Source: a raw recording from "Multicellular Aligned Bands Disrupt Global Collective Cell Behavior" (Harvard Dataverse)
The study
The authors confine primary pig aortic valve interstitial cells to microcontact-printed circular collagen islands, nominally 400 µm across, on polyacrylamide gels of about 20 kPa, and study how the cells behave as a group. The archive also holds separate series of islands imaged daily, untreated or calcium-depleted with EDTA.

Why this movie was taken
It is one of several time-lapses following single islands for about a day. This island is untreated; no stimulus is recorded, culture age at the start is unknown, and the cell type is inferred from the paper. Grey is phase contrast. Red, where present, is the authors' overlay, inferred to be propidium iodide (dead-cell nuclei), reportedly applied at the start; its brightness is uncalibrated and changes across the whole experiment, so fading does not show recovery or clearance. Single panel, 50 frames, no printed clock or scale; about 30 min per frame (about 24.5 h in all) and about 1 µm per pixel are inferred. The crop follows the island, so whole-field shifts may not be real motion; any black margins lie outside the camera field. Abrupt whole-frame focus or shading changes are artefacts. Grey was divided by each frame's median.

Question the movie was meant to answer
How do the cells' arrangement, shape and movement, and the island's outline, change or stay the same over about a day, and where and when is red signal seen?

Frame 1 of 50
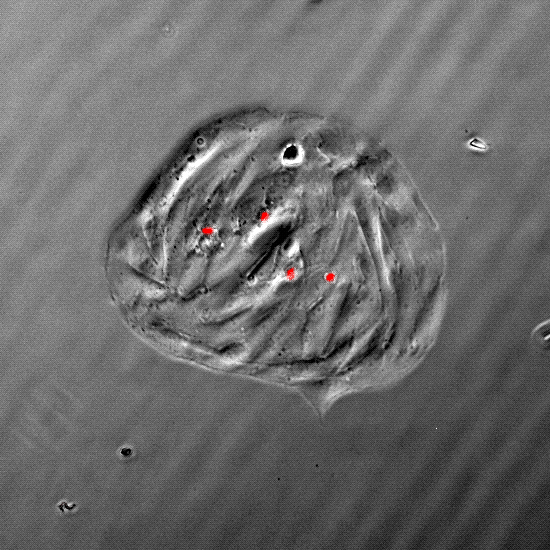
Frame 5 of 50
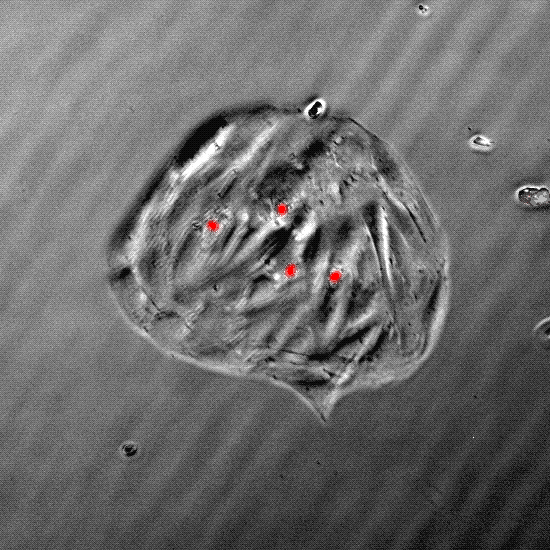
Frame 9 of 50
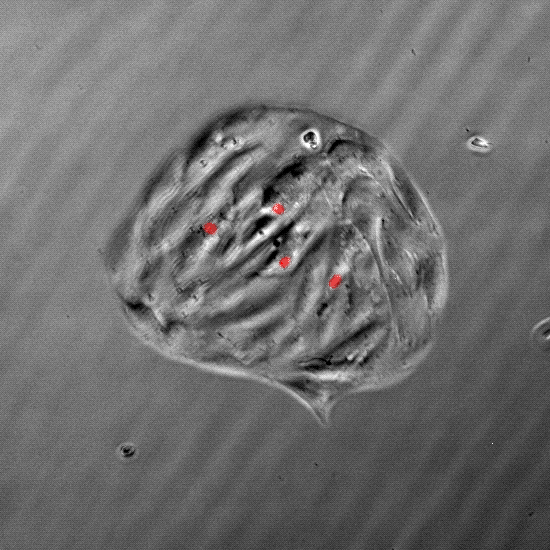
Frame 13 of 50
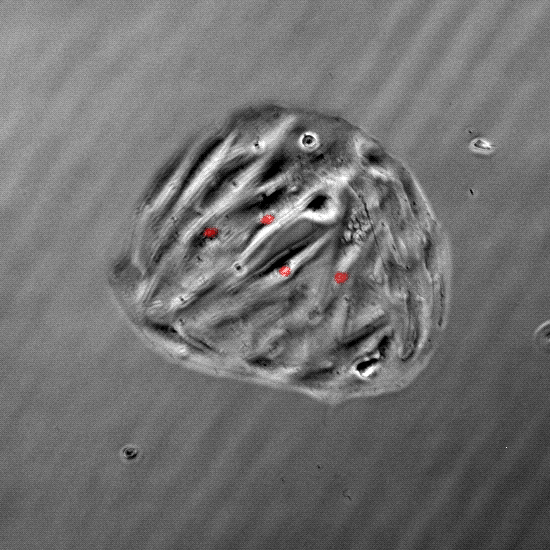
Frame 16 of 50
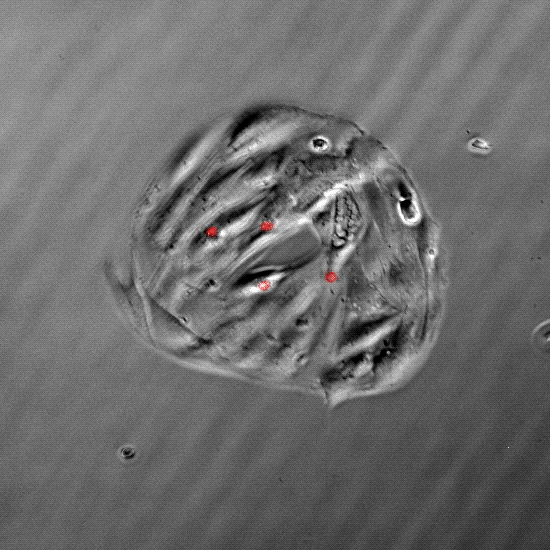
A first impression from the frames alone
The outward tab collapses twice and is rebuilt to the same tip along a persistent thread. The tab is lost at about 12-13 and by 36, each time beside a newly rounded cell. A thin thread still reaches the old tip, and cells refill it (16-30; 38-50). The second time two lobes appear and one spindle spreads outside the rim along the thread. Retraction fibres guiding daughters back is described in other adherent cells (PMC7614879). Here the memory seems to outlast two collapses and to restore the collective outline, which is an inference.

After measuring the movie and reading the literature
A cell tab repeatedly retracts, regrows to one spot
On one island of heart-valve cells, a small pointed tab outside the edge pulled back six times in about a day and each time grew out again to nearly the same spot, most likely because something sticky holds its tip there.

What could not be tested comes first. Neither the printed collagen nor matrix left by cells is imaged, cells are unlabelled, and nobody cut the thread, so the cause of what follows is inferred.

On one island a pointed tab about 40 px long sticks out beyond the lower edge. The first reader saw two collapses and a return to the same tip. There are six withdrawals: two full (12-18, 36-38) and four partial (24, 27, 33, 44). After all six the tip is back within two frames, in an area 14 px wide and 10 px deep (the depth is partly set by the scoring threshold). Registration to two specks is good to about 1 px, with a 2.5 px step at the focus change. One measure puts the tip 10 px to the right just after the second collapse and another does not, so the return is close rather than exact.

Both full collapses have a rounded cell alongside. The second is the clearest: tab present at 35, ball at 36, two lobes at 37, spindle with a process towards the old tip at 38, tip reached at 39. Division and respreading along a retraction fibre is the natural reading of this single sequence. The four partial withdrawals have no rounded neighbour, so division is not needed for loss or return.

A faint line to the old tip remains during withdrawal. Against places equally far from the rim it beats all 22 controls in 7 of 14 frames and all but one in 5, and is not detected in 2. It is upright in one episode and curved in the other but ends at the same point. A simpler statistic missed it in most frames.

Could processing have made this? The authors' crop follows the island, hence the registration; averaging was used only to display the line, and the frame-by-frame test does not depend on it. Grey scaling cannot create a returning tab.

The simplest account is an adhesive fleck outside the print, or deposited matrix, holding the tip (about 0.75), with a retraction fibre often attached. The tip exists in frame 1, the island is misshapen, and at the left rim cells likewise recede from a thin edge and refill it. Three other islands show no fixed tab, though none offers a real test. My search for other tabs here failed its positive control.

Respreading along retraction fibres (PMC7614879) and return to footprints (PMC8257581) are known. The source paper could not be opened. What remains new is the instance, not a mechanism; collective memory of the outline is not supported.

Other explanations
1. Retraction-fibre memory alone, without a special site. For: frames 35-39; a line in most withdrawn frames. Against: does not explain the first tip; 4 of 6 returns have no rounding. About 0.2 as sole cause; as a contributor to 36-39 about 0.6 (n = 1 sequence).
2. Collective outline memory (first reader). Against: one or two cells refill one spot; 0 of 3 other islands. About 0.03.
3. Drift, crop or focus artefact. Against: two landmarks; the edge moves about 20 px while the tip does not follow. About 0.01. Focus change at 25/26 adds up to about 2.5 px.
4. Line is debris, a gel scratch or a shading stripe. Against: near vertical in 12-18, curved in 36-38, ending at the same point; stripes are straight and diagonal. For: weak contrast, controls equal it in some frames. About 0.05.
5. Rounding causes every loss. Against: 4 of 6 losses have no rounded neighbour. Rejected as general; for the two full collapses it is an association, 2 of 2.

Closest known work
Nearest: PMC7614879 (opened at matching passages): MCF10A daughters respread along retraction fibres into the mother's footprint, fibres acting as shape memory. Same: rounding, line to the old tip, respreading along it (frames 35-39). Differs: epithelial cells, fibres stained, finer timing, no tab outside a print. 
PMC8257581 (opened at matching passages): MDCK cells leave fibronectin and laminin footprints and turn back towards visited areas. Same: return to visited substrate. Differs: tracks, matrix stained.
Abstract only: PMC9106588, PMC7521479, PMC5752030.
What is left as new: only the instance, one off-pattern tab reused through six withdrawals, four of them without a rounded neighbour. No new mechanism is shown.

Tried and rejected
Straight-line thread statistic: confounded by stripes. Traced path with far-background controls: possible bias from the cell-edge halo, so repeated with rim-matched controls, which weakened frames 12 and 44 and strengthened 36-37. Fixed-band tip limits x, so repeated unrestricted. Whole-rim search for other outward points: failed its own positive control, finding the known tab (about 70 degrees) in only 6 of 50 frames, so it cannot say whether the tab is unique; it flagged the left rim (170-190 degrees), where cells were seen to recede from a thin edge. Rounding at 12-13 could not be shown to be division: no clear pair.

